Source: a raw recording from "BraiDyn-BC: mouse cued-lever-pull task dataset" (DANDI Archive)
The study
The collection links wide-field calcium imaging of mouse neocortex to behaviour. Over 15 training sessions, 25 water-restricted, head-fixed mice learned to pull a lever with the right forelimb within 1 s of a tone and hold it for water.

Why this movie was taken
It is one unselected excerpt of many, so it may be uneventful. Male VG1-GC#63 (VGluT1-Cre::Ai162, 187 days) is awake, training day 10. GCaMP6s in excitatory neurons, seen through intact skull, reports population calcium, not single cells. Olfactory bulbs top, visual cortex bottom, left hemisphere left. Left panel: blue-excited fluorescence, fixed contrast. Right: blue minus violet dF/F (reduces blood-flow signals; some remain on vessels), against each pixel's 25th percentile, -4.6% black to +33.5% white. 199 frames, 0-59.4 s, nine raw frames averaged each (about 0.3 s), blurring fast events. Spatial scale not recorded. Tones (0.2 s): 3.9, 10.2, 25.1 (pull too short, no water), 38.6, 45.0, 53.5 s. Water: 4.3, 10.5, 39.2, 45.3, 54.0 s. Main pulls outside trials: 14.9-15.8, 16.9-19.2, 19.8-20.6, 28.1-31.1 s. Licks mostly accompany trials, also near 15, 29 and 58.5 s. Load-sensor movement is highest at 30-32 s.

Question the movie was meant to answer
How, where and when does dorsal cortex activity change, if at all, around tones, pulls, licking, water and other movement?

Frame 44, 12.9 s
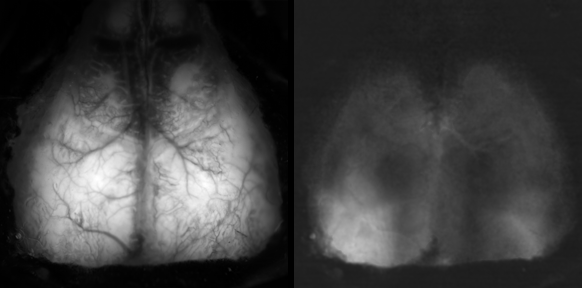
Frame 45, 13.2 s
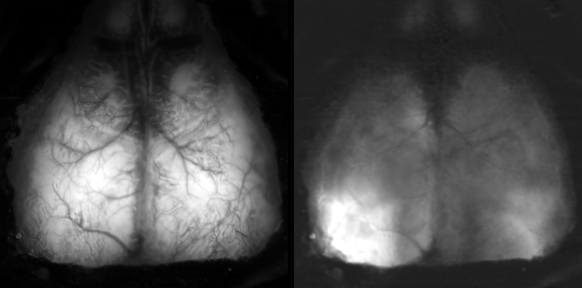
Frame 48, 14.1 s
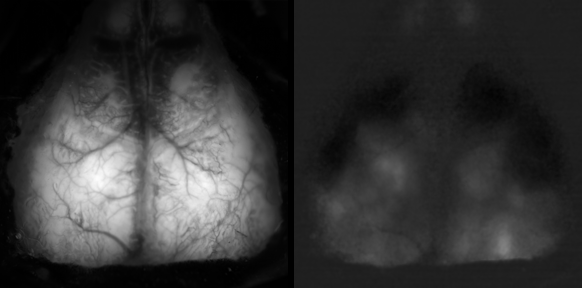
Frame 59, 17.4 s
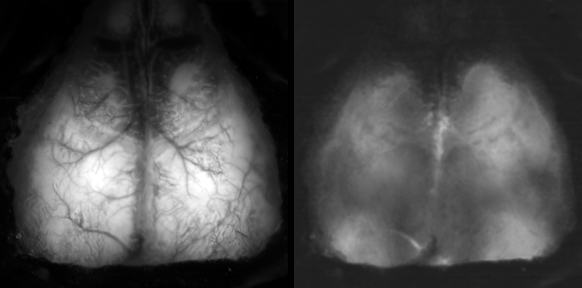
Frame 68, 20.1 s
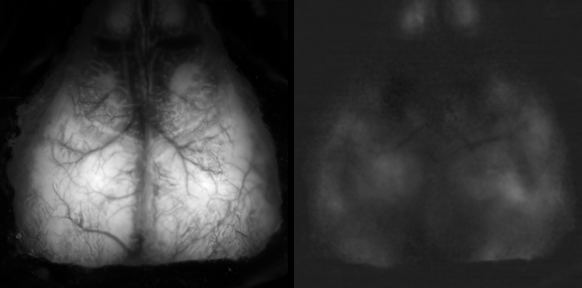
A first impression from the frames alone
Rare left-dominant visual-area bursts with a straight medial border recur about 31 s apart. Frames show the left occipital area exceeding the display range at 13.2 and 44.4 s, with nearly the same straight medial edge both times and a weaker or narrower right focus. A milder patch with the same left edge appears at 42.3 s, about 2 s before the second burst. The edge recurs in place, which suggests a functional area boundary rather than a spreading wave. Sinus and posterior vessel are dark during the peaks, unlike movement-onset episodes. No visual stimulus is described. Inference: eye movement or visual input, a spontaneous thalamocortical burst, or less probably an abnormal synchronous event.

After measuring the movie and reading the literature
Brief visual-cortex bursts, sometimes stronger on one side
While a mouse worked in darkness, the visual part of its cortex lit up strongly for about a second at a time; across three sessions 14 such bursts were mostly two-sided, with the left clearly stronger in two and the right clearly stronger in two.

First, what is missing. The cause needs eye video, unaveraged frames, field potentials and this mouse's visual map; none could be used here. What follows describes bursts, not their trigger.

Twice in this minute the left occipital cortex of a mouse working in darkness became by far its brightest region. At 13.2 s it rose from 1% to at least 30% within two averaged frames and was back to 5% within 0.9 s; at 44.4 s it passed 32%. The display clipped both peaks, but the blue panel did not and shows the same size. The implied violet change stays within about 3 points of zero in unclipped frames, so blood flow or lamp flicker is unlikely.

The medial border is real: its steepest fall is within about a pixel of the same place in both bursts, in unsaturated data. But it is not special to these events. Over 14 bursts in three sessions of this mouse it falls in the same narrow window in 10, and so it does in 16 of 39 small occipital rises. That is what a permanent area border would give. No equally stable border appears on the right. The smaller patch at 42 s ends 10-16 pixels further out, so the first reader's 'same left edge' is wrong there.

Left dominance is not a stable property. Of the 14 bursts, 4 are left-stronger, 4 right-stronger and 6 balanced; only 2 and 2 are clearly one-sided. Left and right occipital traces correlate at 0.91-0.94, so activity is mainly bilateral. In the strongest right-sided burst, neighbouring parietal and lateral cortex lean right as well, so the asymmetry there is not purely visual; in the 13.2 s burst it is. One event of this sort appears in another mouse, and two other clips have none.

Averaging nine raw frames blurs onset and width, so an initiating site or spread within 0.3 s would be missed, and event width cannot be compared with interictal events. Normalising to each pixel's 25th percentile in a single minute can change amplitudes and the left-right index somewhat, but it cannot make the index change sign within one clip, as it does in rec_16131026. The clips are one-minute excerpts, so rates are uncertain.

The best account is brief, mostly bilateral internally driven activation of visual cortex. Saccade-related input is possible but untested. Interictal-like events remain possible: bursts are large and brief, and one clip reaches about 0.12 Hz, although the authors report no aberrant events in these animals. The nearest opened paper, PMC6510533, already reports bilateral ongoing activity with weaker coupling in monocular V1. What is left is a description of individual bursts in one mouse.

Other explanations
1. Eye-movement signal as the trigger (about 30%; a version of the best explanation). For: V1 has a direction-dependent non-visual saccade input and head-fixed mice make about 3 saccades/min (PMC9534749). Against: preference is cell by cell, no whole-hemisphere asymmetry in passages read. Untested: eye video not available.
2. Light reaching one eye, e.g. leaked excitation plus eye movement (about 10%). For: unilateral visual responses are contralateral. Against: darkness, opaque cement, light shield; most bursts are bilateral.
3. Interictal-like event (about 10%). For: large, brief, and reported occasionally in visual cortex. Our finding that most bursts are bilateral removes part of the argument against it. Against: published events are mostly fronto-lateral and >0.1 Hz; the authors report no such signs in these animals. Rates here are 2, 7 and 5 per 59 s, so the 7-peak clip (about 0.12 Hz) does reach that rate. Not excluded without field potentials or raw frames.
4. Ordinary movement/arousal activation (not separable). Load sensor against occipital excess: r -0.15, 0.43, -0.47 in 2 s bins: inconsistent. Many bursts carry a frontal rise as well.
5. Blood flow or motion (about 3%): implied violet near zero.
6. Processing: see report; averaging cannot create the edge or side bias.

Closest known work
Nearest opened: PMC6510533 (by passage). Same: ongoing widefield activity in awake mice is largely bilateral, less so in monocular V1. Differs: statistical, task with a screen; single large visual-area bursts not described in passages read. Left as new: only the description of individual bursts in darkness and a count of their side in one mouse.
PMC9534749 (by passage): non-visual saccade responses in V1 units; no widefield hemispheric map in the passages.
PMC5604087 (by passage): large brief epileptiform GCaMP events, nearly always symmetric, mostly fronto-lateral; no Ai162 in the incidence tables read.
PMC5550430 (not opened, abstract): drug-induced V1 seizures and interictal events starting as standing waves.
PMC10506534 (not opened, abstract): saccade-responsive neurons in visual areas.

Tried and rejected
Fixed left-sided focus: rejected (4 of 14 left, 4 right, 6 balanced). 31 s periodicity: unsupported, one interval. Same edge at 42 s: rejected. Edge unique to bursts: not supported (10/14 against 16/39 small rises). Stable mirror edge on the right: not found. Edge from display clipping: rejected (unclipped blue panel). Movement as a simple driver: inconsistent sign. Olfactory-bulb signal as arousal proxy: weak and inconsistent, |r| up to 0.35. Not testable: raw frames, eye video, field potentials, separate violet channel.

